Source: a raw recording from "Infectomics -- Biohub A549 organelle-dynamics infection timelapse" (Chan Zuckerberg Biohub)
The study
Live A549 human lung adenocarcinoma cells carrying fluorescent reporters were filmed in 3D over time on Mantis, a combined label-free and light-sheet microscope, with or without virus. With this marker there are 30 dengue fields (MOI 5) and 6 uninfected fields.

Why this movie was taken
It is one recording of a collection on organelle dynamics during infection, not chosen for what it shows; it may be uneventful. It is labelled dengue virus, MOI 5. Left: fluorescence, green = SEC61B (endoplasmic reticulum), magenta = pAL40 (viral infection reporter). From general knowledge, not the record, such sensors are anchored in the endoplasmic reticulum and move into the nucleus when cut by the viral protease. Right: label-free phase of the same field, one plane. 67 frames, 30 min apart, 3 to 36 h after infection (taking the archive's 'hours post perturbation' as the first frame); 0.227 µm per pixel. Fluorescence is a projection that may not span the whole cell depth, shown with gamma 0.7; bright parts can saturate. Bleaching, drift and focus are uncorrected. Row C wells look unlike row D whatever their label, so an unrecorded treatment is possible.

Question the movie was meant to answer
Do the endoplasmic reticulum marker, the infection reporter and the cells' shape or number change over this period, and if so when and in which cells?

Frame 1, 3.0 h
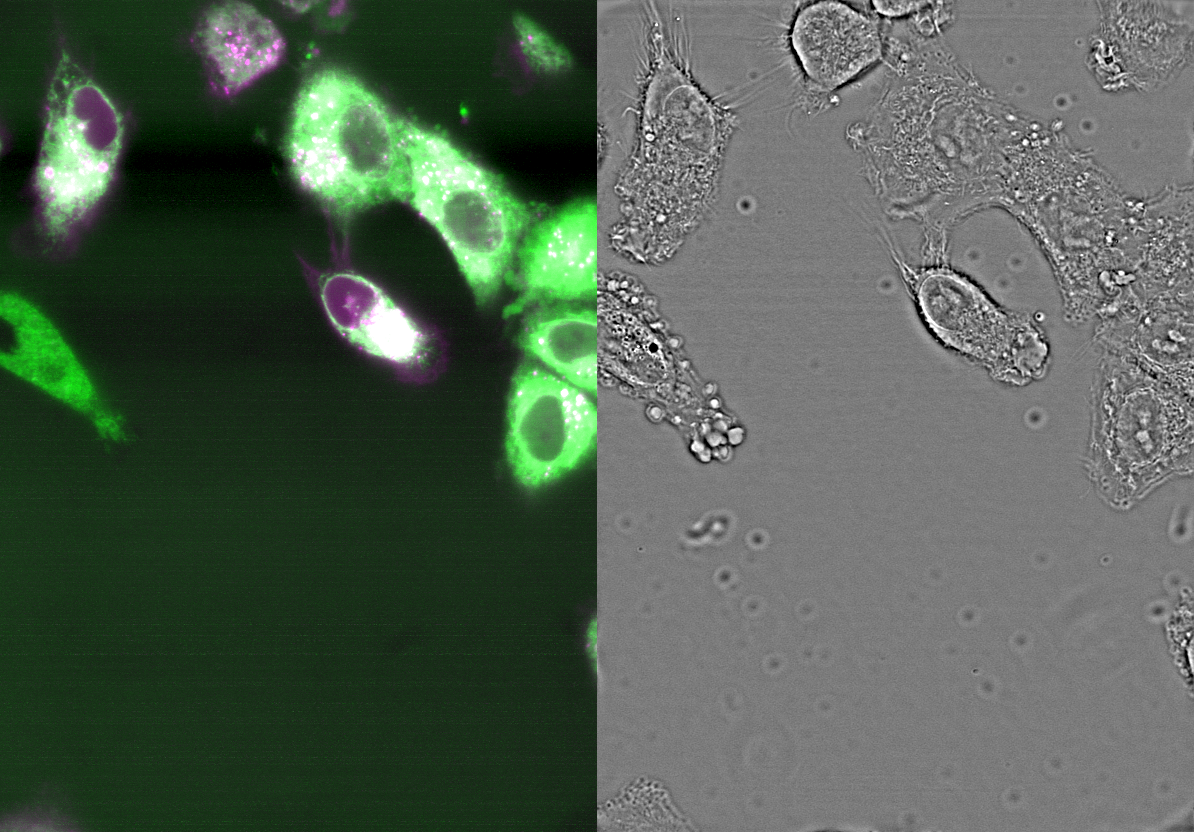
These A549 lung epithelial cells carry SEC61B, a subunit of the translocon through which new proteins enter the endoplasmic reticulum (ER), so it marks the ER and the nuclear envelope continuous with it. Dengue virus uses that membrane: in other work its RNA is translated there into a polyprotein, which the viral protease NS2B-NS3 helps cut, and the ER is remodelled into replication compartments. The pAL40 reporter probably sits in the ER until that protease frees it to enter the nucleus; with a similar ER-anchored reporter, nuclear signal began to rise about 8 h after dengue infection (PMC9640912). The movie asks whether that happens, in which cells, and at what cost.

At 3 h most cells in the cluster are spread and attached, with SEC61B filling the cytoplasm and bright puncta where both markers overlap, perhaps lysosomes or reporter aggregates. Two narrower cells differ in marker balance: reporter is strong relative to SEC61B, reaches thin cell edges and stands out in nuclei with little ER over them, while ER piles up beside the nucleus. Yet their nuclei hold less reporter than their cytoplasm, and cluster nuclei hold about as much as the left cell's, the smaller cell's being roughly 1.6-fold higher. Uninfected cells of this series look the same at this time, so this is probably an uncut or leaky baseline. One cell at the top is rounded, and a SEC61B-positive cell with almost no reporter carries blebs at its tip, from stress, loose attachment or recent division. Cleavage must be judged as nuclear gain above this start.

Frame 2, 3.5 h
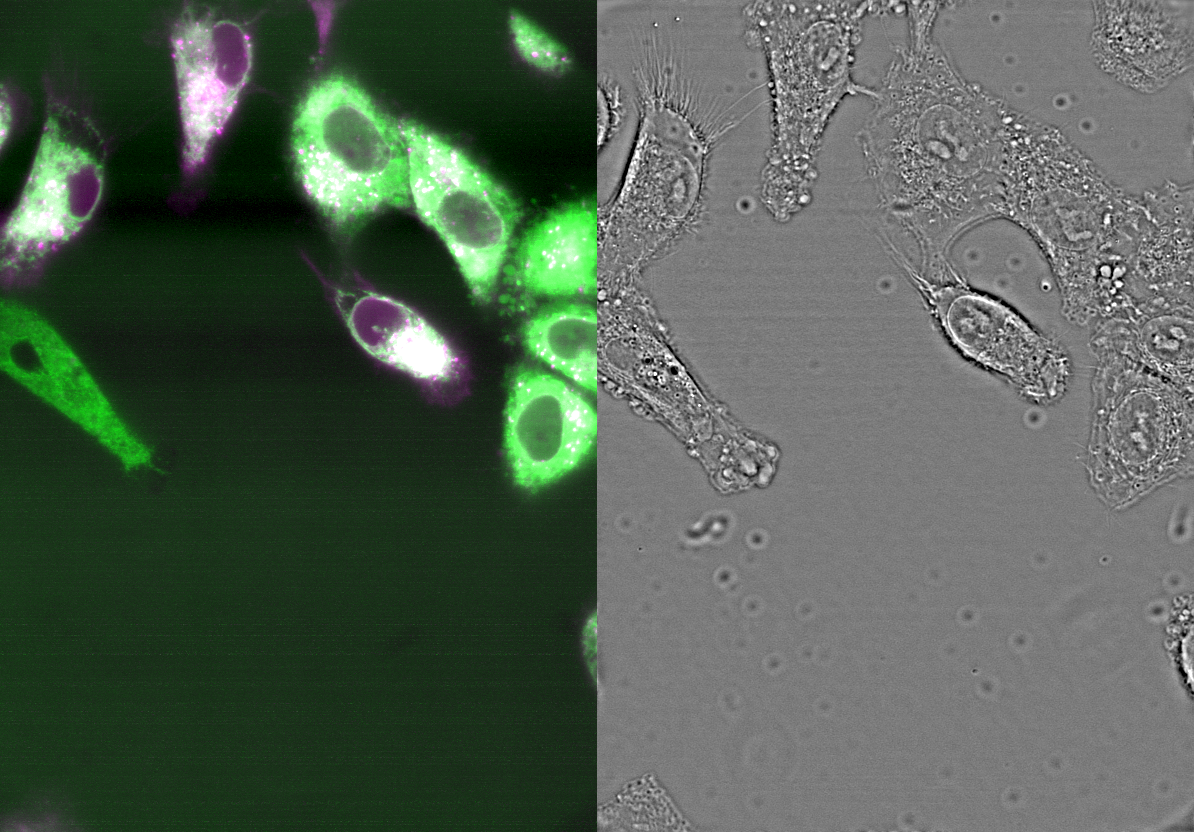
The cells are mainly crawling and re-spreading, with no clear new sign of viral protease activity. The rounded cell at the top has probably flattened into an elongated, attached cell, which fits recovery from division or loose attachment better than stress. Its nucleus is now visible and contains reporter, but flattening may simply have exposed a pool already there.

The two reporter-rich cells keep their nuclear pool while they move. The left one shifts away from its fringe of retraction fibres, and the smaller one draws away from the upper cluster cells, its tethers thinning. In both, reporter reaches thin edges beyond the SEC61B-labelled ER, which suggests a diffusible or plasma-membrane pool. Uninfected cells of this series show the same reporter-lined edges, so viral cleavage is not needed to make them.

The blebbed cell is also viable enough to advance: its tip extends into open space, SEC61B-marked ER follows, and the large bleb cluster has given way to a broader edge. In narrow and cluster cells alike, nuclear reporter stays below that of the cytoplasm.

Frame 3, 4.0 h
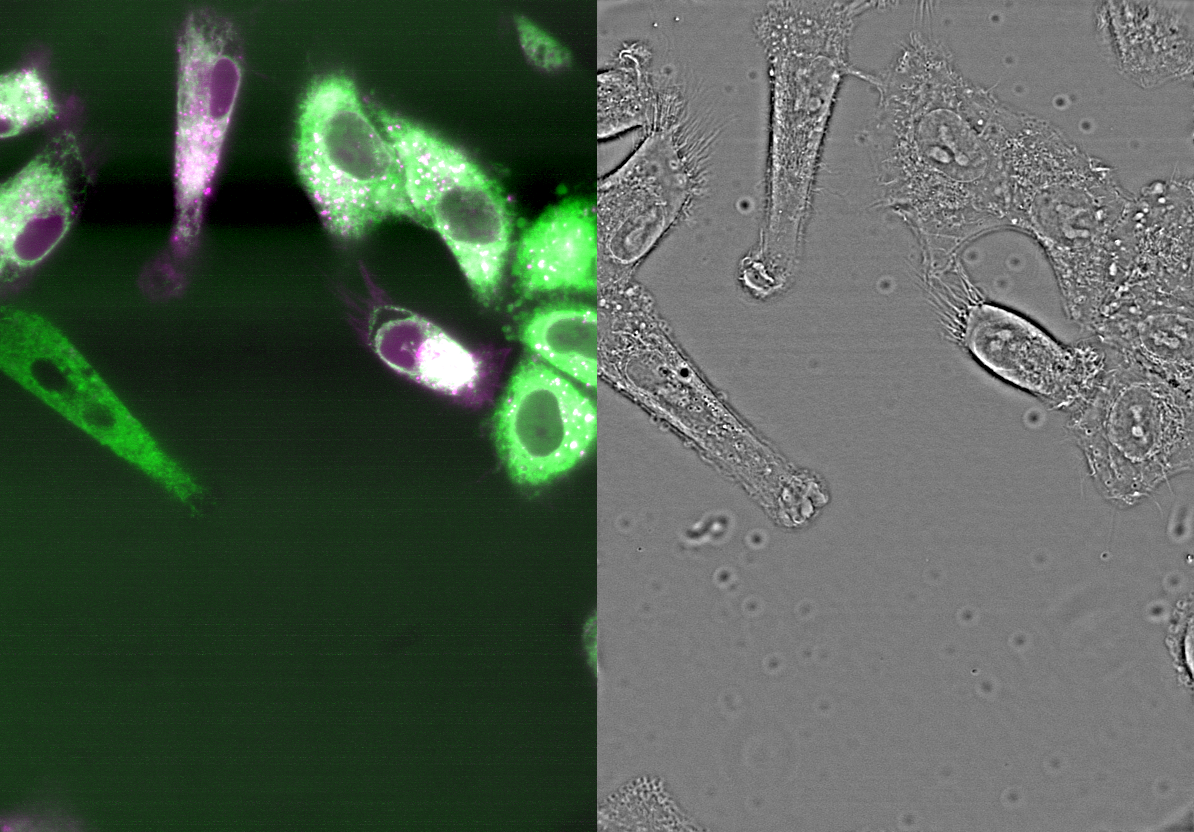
The cells are still mainly migrating, and viral protease activity has no clear new signature. The top cell stretches into a long, narrow shape and pushes out a ruffled terminal lobe. Reporter fills this lobe while only faint ER strands reach into it, which again suggests a soluble or surface pool ahead of the slower-following ER.

The smaller reporter-rich cell has crossed the gap and its leading edge now touches the lower cluster. It looks thicker in phase, its tethers trail behind, and an ER strand loops off the nuclear envelope, probably pulled by retraction. Its nucleus keeps the reporter, as does that of the left cell and of another cell entering beside it.

The SEC61B cell with little reporter keeps advancing. A second ER-poor oval now shows beside its nucleus, perhaps a vacuole or second nucleus. The spread cluster nuclei carry a similar faint reporter level beneath a brighter SEC61B signal, so the cells differ more in marker balance than in nuclear reporter, and that difference persists rather than grows.

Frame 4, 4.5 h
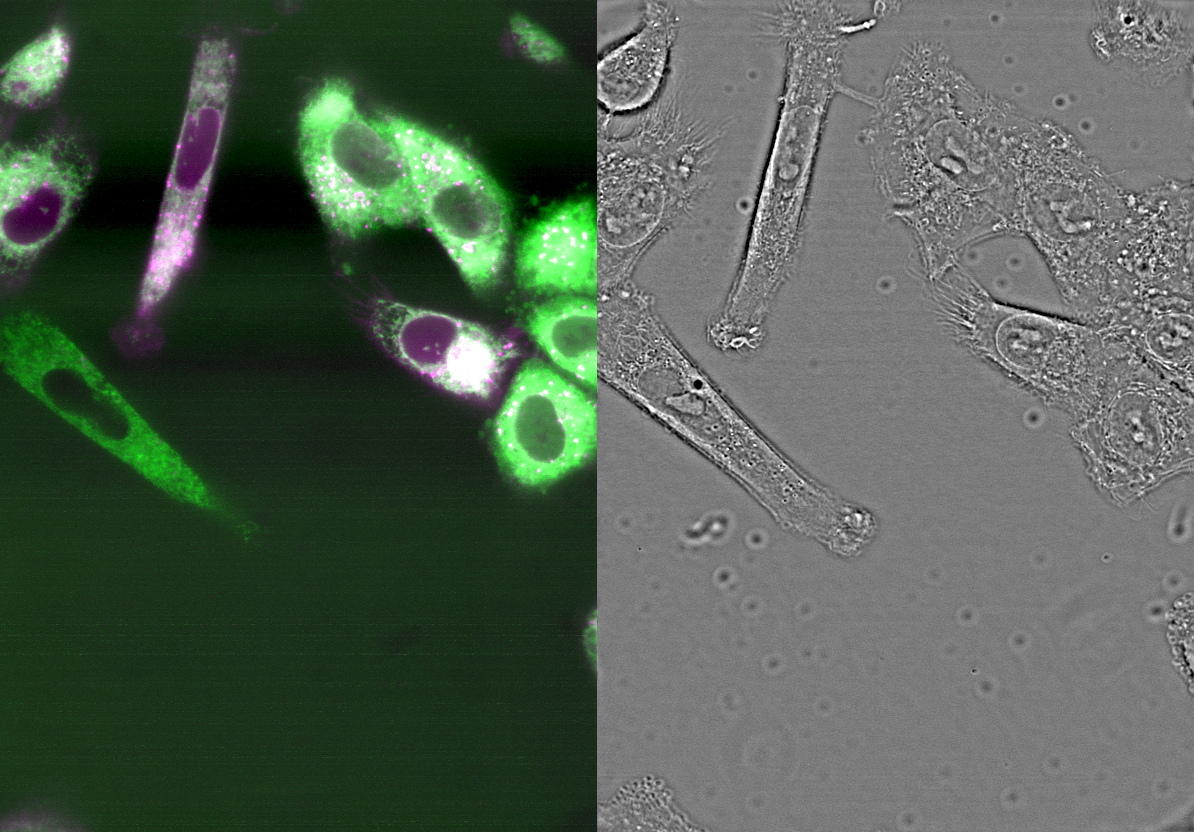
The smaller reporter-rich cell is settling into the cluster by spreading. In phase it changes from a thick, bright-edged oval to a flat cell with a visible nucleus and nucleoli, bridging the upper and lower neighbours. The single ER loop behind its nucleus is replaced by a mesh of SEC61B-marked tubules, so the ER is probably being drawn out along with the flattening cytoplasm. The dense SEC61B and reporter mass beside the nucleus stays, so rounding alone did not cause it.

The top cell keeps migrating behind its reporter-filled, ER-poor lobe; its nucleus moves forward and lengthens, probably squeezed by the narrow body. Its clearer nuclear reporter could reflect this shift in shape and position rather than new cleavage.

In the low-reporter cell, the two ER-poor ovals now appear as one long nucleus, so my vacuole or second-nucleus reading was probably wrong: ER overlying its middle would explain it. The spread cluster nuclei still show no clear reporter gain.

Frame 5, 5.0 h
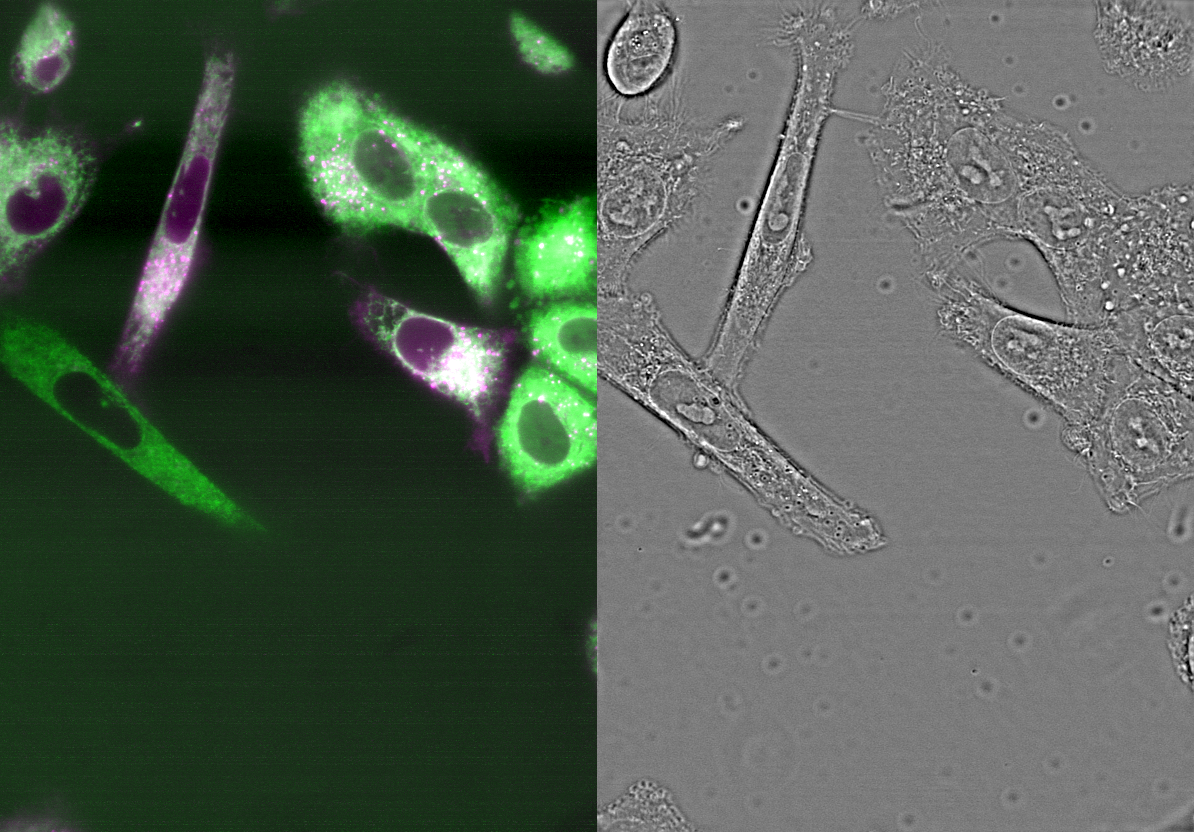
The elongated reporter-rich cell has run into the low-reporter cell, its narrow front now ending against that cell's flank. Its broad terminal lobe has been lost, and a small ruffle has formed on its side nearer the nucleus. This fits contact inhibition of locomotion, in which a blocked front collapses and the cell protrudes elsewhere, but one interval cannot establish it.

The smaller reporter-rich cell keeps spreading. Its ER mesh opens into wider polygons, and a reporter-filled, ER-poor protrusion extends beside the lower neighbour. Its dense perinuclear mass is now looser and more granular, so it is less fixed than I suggested and probably partly reflects cell thickness.

In the left cell, the nucleus has become notched, with ER in the cleft. The cell above it has rounded in phase; its reporter-containing nucleus is now distinct, but this may be exposure rather than import. The spread cluster nuclei show no clear gain, so viral protease activity still has no new signature.

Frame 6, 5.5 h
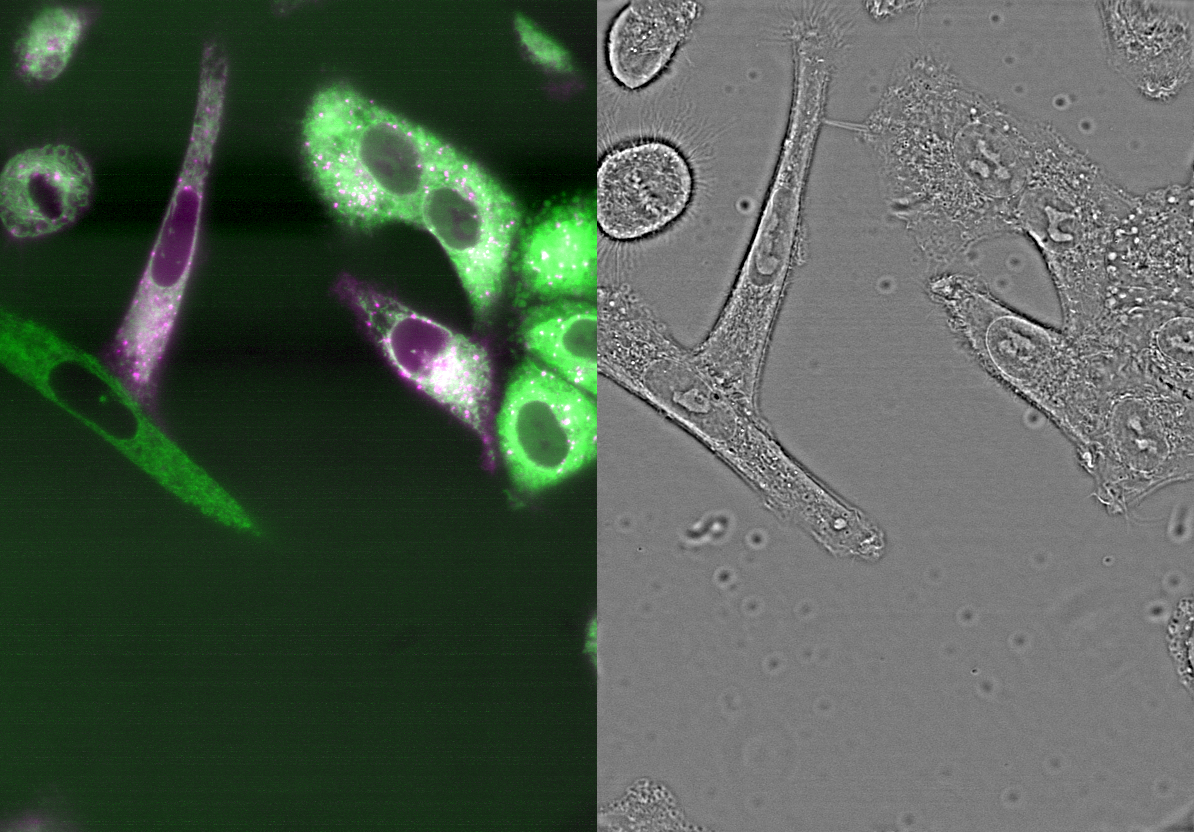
The left reporter-rich cell has entered mitosis. In 30 min it has rounded up, staying tethered by radial retraction fibres. Its nuclear outline is gone, and a granular band, probably chromosomes at or near metaphase, crosses its middle. SEC61B-marked ER now lies in curved sheets toward the periphery, leaving an elongated, ER-poor centre. Reporter is pushed out of that centre as well, to less than half of its level in the nucleus 30 min earlier and about a quarter of that in the surrounding cytoplasm. The nuclear pool was therefore probably soluble rather than chromosome-bound, dispersing when the envelope broke down and kept out by packed chromatin. The notch seen at 5 h may have been a prophase indentation of the nuclear envelope. Carrying this reporter has not prevented the cell from entering division.

The smaller reporter-rich cell has partly reversed its spreading: its links to the upper neighbour have gone, leaving a thick, reporter-filled tip, and the ER mesh behind it has narrowed. The elongated cell instead broadens where it meets the low-reporter cell, so the collision has not made it retreat. Spread cluster nuclei still show no clear reporter gain.

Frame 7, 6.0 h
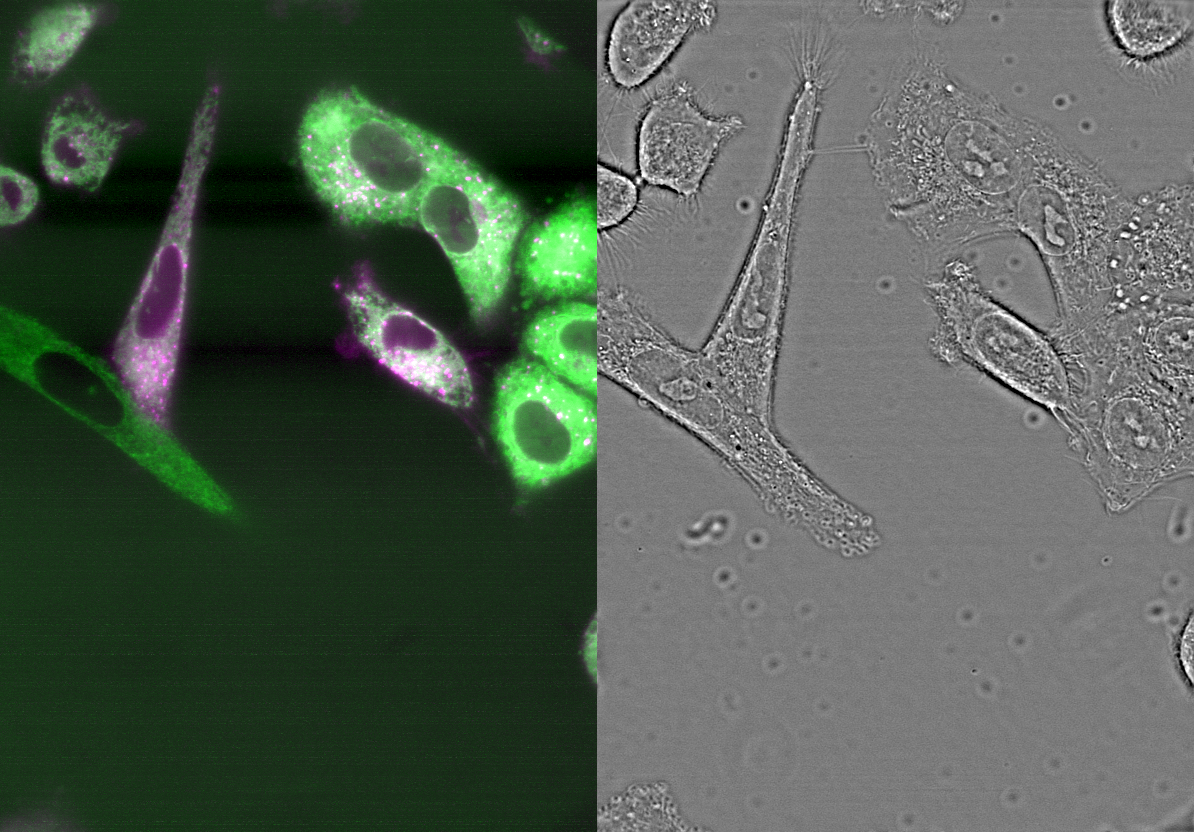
The mitotic cell has divided. Within 30 min it has gone from an apparent metaphase to two daughters joined by a thin bridge, probably the midbody. The upper daughter is already re-spreading with pointed protrusions. SEC61B-marked ER has returned to a mesh around each daughter's small nucleus, and reporter is back in both. In the upper daughter the nuclear area now carries about three times the signal of the reporter-poor chromosome region at metaphase, so the pool probably re-entered as envelopes re-formed rather than riding on the chromosomes. This refilling follows division and need not mean new viral cleavage. The daughters separated roughly across the long axis of the earlier ER-poor oval, so that oval more likely marked the chromosome plate than the spindle's length.

The smaller reporter-rich cell pulls off its lower neighbour, leaving retraction fibres, and thickens while reporter-filled, ER-poor lobes emerge at its opposite end. This looks like a polarity reversal, though early rounding is possible. The elongated cell draws in its tail and moves its nucleus toward the contact, further weakening contact inhibition. Spread cluster nuclei show no clear reporter gain.

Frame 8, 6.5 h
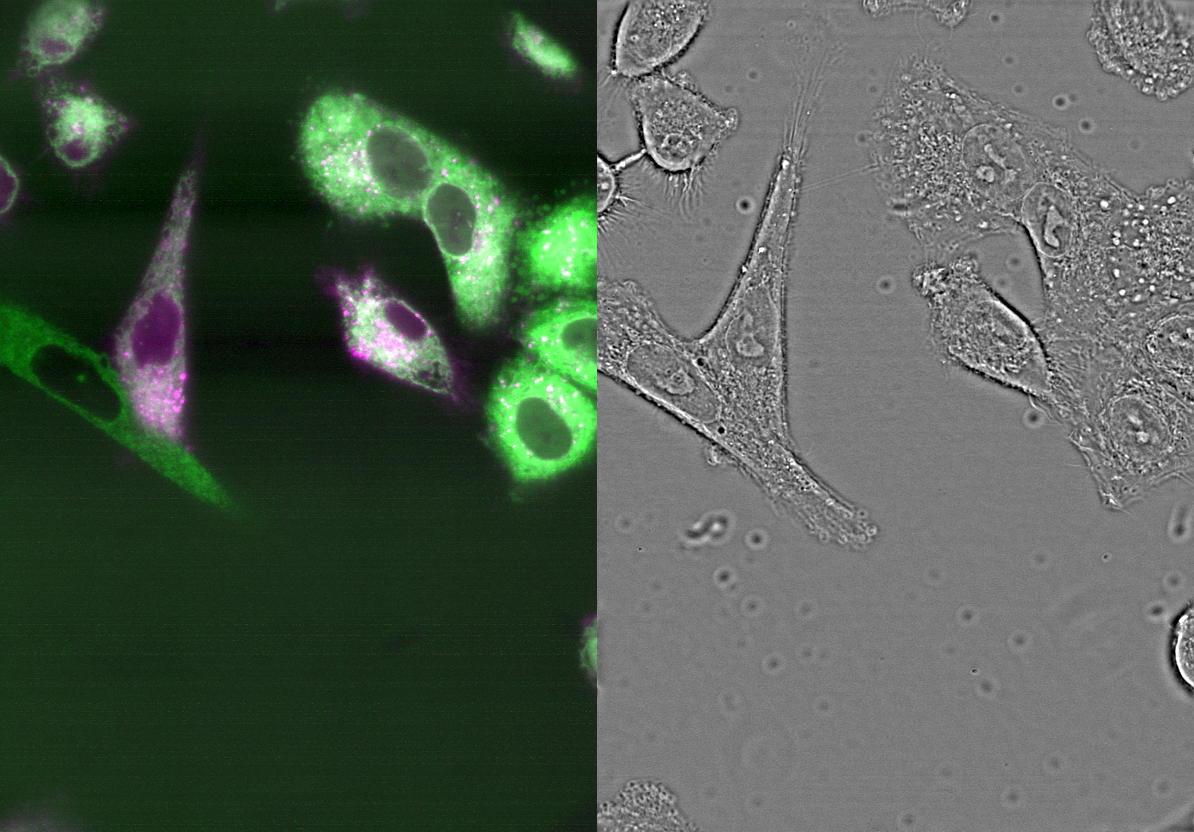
The elongated reporter-rich cell is drawing in its tail and broadening around its nucleus. Its trailing tip shortens, leaving retraction fibres, and the nucleus changes from a long oval to a shorter, wider, lobed shape. Release of side-to-side squeezing probably explains this, supporting the earlier view that the narrow body had stretched the nucleus. Larger reporter puncta gather near the contact with the low-reporter cell, perhaps clustered lysosomes or aggregates; the nuclear pool shows no clear gain.

The smaller reporter-rich cell keeps its ER-poor lobes opposite the cluster and has not rounded, favouring polarity reversal over mitotic entry. Its nucleus sits to one side while the ER mesh opens at the rear.

The two daughters remain linked by a drawn-out bridge, so abscission is probably incomplete. In the upper daughter, ER is heaped to one side of the reporter-containing nucleus as it repositions. Spread cluster nuclei still give no clear sign of new protease activity.

